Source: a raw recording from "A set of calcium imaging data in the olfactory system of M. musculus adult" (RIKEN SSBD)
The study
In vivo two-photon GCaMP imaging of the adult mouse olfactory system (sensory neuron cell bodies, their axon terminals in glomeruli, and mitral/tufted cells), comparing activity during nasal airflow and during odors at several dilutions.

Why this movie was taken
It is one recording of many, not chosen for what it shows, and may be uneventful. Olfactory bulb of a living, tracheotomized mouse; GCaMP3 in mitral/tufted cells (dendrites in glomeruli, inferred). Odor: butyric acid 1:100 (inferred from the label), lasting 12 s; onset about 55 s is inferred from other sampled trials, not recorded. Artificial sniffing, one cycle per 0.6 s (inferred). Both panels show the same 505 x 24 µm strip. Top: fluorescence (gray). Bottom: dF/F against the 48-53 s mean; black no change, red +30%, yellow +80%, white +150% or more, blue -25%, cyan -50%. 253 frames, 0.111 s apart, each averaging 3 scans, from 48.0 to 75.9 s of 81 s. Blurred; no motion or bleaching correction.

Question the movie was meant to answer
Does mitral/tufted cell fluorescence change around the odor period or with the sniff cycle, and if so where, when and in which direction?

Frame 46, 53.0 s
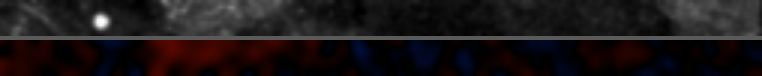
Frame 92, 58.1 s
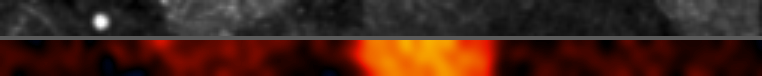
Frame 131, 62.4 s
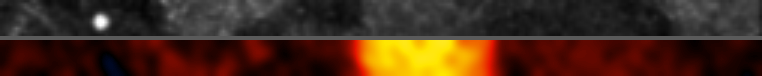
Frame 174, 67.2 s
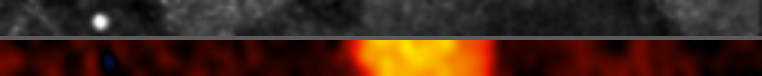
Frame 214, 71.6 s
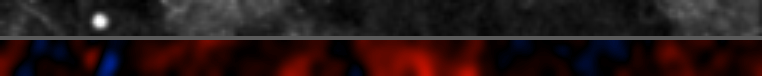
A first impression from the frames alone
Neighbouring glomeruli keep different sniff phases during odor, and the wide one's phase moves relative to its pre-odor rhythm. Seen: during odor the recruited tuft peaks first and the wide glomerulus follows about 0.15 s later (a quarter of the 0.6 s cycle) on sniff after sniff. At 62.4 and 67.2 s the recruited tuft is near its peak while the wide one is low. Earlier measurement in the notes puts the wide rhythm about 0.1 s later during odor than in clean air. Inference: an airflow-driven and an odor-driven input with different latencies may add in the wide glomerulus, so odor changes timing as well as amplitude. Slower receptor transduction or inhibition arriving from the earlier glomerulus are alternatives. Shared motion cannot easily produce a stable lag between two tufts in one image plane.

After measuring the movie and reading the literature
Odor delays one glomerulus's sniff rhythm beside another's
In four of four trials from one spot in one mouse's olfactory bulb, butyric acid made two neighbouring glomeruli pulse about 0.15 s apart within each sniff, and the one already pulsing in clean air pulsed about 0.09 s later than before; this matches an odor-driven timing shift already published by the lab that probably made the movie.

Some tests the claim needs could not be run: no blank-air trial, other odor, other dose, airflow trace or unaveraged scan was available. What follows covers four repeat trials of one field.

Two neighbouring glomeruli answer butyric acid at different moments of each artificial sniff. The recruited one, dark at rest, leads. The wide one, already pulsing in clean air, follows by 149-165 ms in the four trials, with wide later in 36 of 36 windows and 80 of 80 sniffs. That is a quarter of the 0.6 s cycle.

The wide glomerulus's own rhythm also moves. Comparing about 3 s on either side of odor onset, it becomes 85-98 ms later in 4 of 4 trials, against null shifts of 17 ms or less in size within pre-odor or odor periods. At odor offset it moves back 49-83 ms. A dim strip gives a larger figure, from about 45 to 140-162 ms, but that strip brightens in odor and its phase moves by up to about 30-40 ms, so it is not a neutral clock and 0.085-0.1 s is the safer number. Return after odor may be incomplete.

Artefacts are unlikely. Injected delays were recovered within 1 ms, bead motion is sub-micron, nothing saturates in the wide tuft, and averaging three scans cannot create a lag between tufts in one image. Spill from the bright neighbour would pull the wide one the other way.

The cause is untested. An airflow-driven rhythm plus a later odor-driven one fits: amplitude and mean both rise, and the subtracted component is alike in four trials. But subtraction always yields some component, this one grows 15-28 ms later during odor in 4 of 4 trials, and it depends on the imperfect dim-strip clock. Inhibition from the earlier glomerulus, receptor latency, adaptation and slow GCaMP3 kinetics remain possible; inhibition alone does not explain the rise in mean.

The finding is probably already published. The record names no paper. The design matches Iwata, Kiyonari and Imai 2017, which I could not open; PMC12506969, which I opened, says that work showed glomerulus-specific airflow-driven oscillations whose phase is shifted by odors. Latency differences between glomeruli, diverse mitral latencies under artificial inhalation and odor phase shifts in putative mitral cells are also in print. What remains is the measured size for this pair and a weak hint that the spacing widens by a few ms per second during odor. The movie is a clean, repeatable example of a known effect.

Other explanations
1. Spill of light from the recruited glomerulus: under 2% for the wide shift. It would pull wide toward lag 0, whereas wide moves away; amplitude falls to a minimum between the two. It may contribute to the dim strip's small advance toward the recruited phase; untested.
2. Motion, focus, display or averaging: about 2%. Sub-micron bead motion, no saturation, and averaging 3 scans treats both tufts alike.
3. Inhibition from the earlier glomerulus: about 20% as a major part. A negative component half a cycle away is the same vector; the mean rise excludes inhibition alone. Not separable.
4. Receptor latency, adaptation of the airflow component, or calcium kinetics: about 30%. Not separable without sensory-terminal imaging or an airflow trace.
5. Odor valve delaying airflow for all glomeruli: about 3%. The dim strip moves by +1 to -31 ms, not later, while wide moves +85 to +98 ms (1.6667 Hz).

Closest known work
Nearest opened: PMC12506969 (passages). It reports second-hand the Iwata 2017 result: odors shift the phase of airflow-driven, glomerulus-specific M/T oscillations. Same phenomenon; it gives no measurements of this pair.
Iwata et al. 2017: not opened, probable source, same method.
PMC7378796 (passages): sniff-locking of OSN, mitral and tufted signals and odor-evoked phase shift in putative mitral cells; by electrophysiology and imaging without this odor or an artificial-sniff clock.
PMC8059884 (passages): glomeruli given one odor differ in glutamate onset latency, consistently across inhalations; same kind of between-glomerulus lag, no shift of a clean-air rhythm.
PMC6597857 (passages): artificial inhalation with two-photon calcium imaging; mitral cells span a wide range of excitatory latencies; clean-air responses were too rare to compare latencies, so the clean-air shift is not tested.
PMC6596515: tried, not in the collection.
Left as new: only the numbers for this pair and a weak lead on slow within-exposure drift.

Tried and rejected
One frequency as clock for the whole trial: 1.6635 versus 1.67 Hz moves pre/post lags by tens of ms, so it was not used alone. The dim strip as an unmoving clock: rejected after a check, because it brightens and its phase moves in odor; adjacent windows at onset replaced it. A fixed late odor component: not upheld, it ends 15-28 ms later than it starts in 4 of 4 trials. Progressive delay of wide: seen against recruited, not against the dim strip. Full return after odor: not shown. Left-dendrite and right-patch rhythms outside odor are too weak to phase reliably.

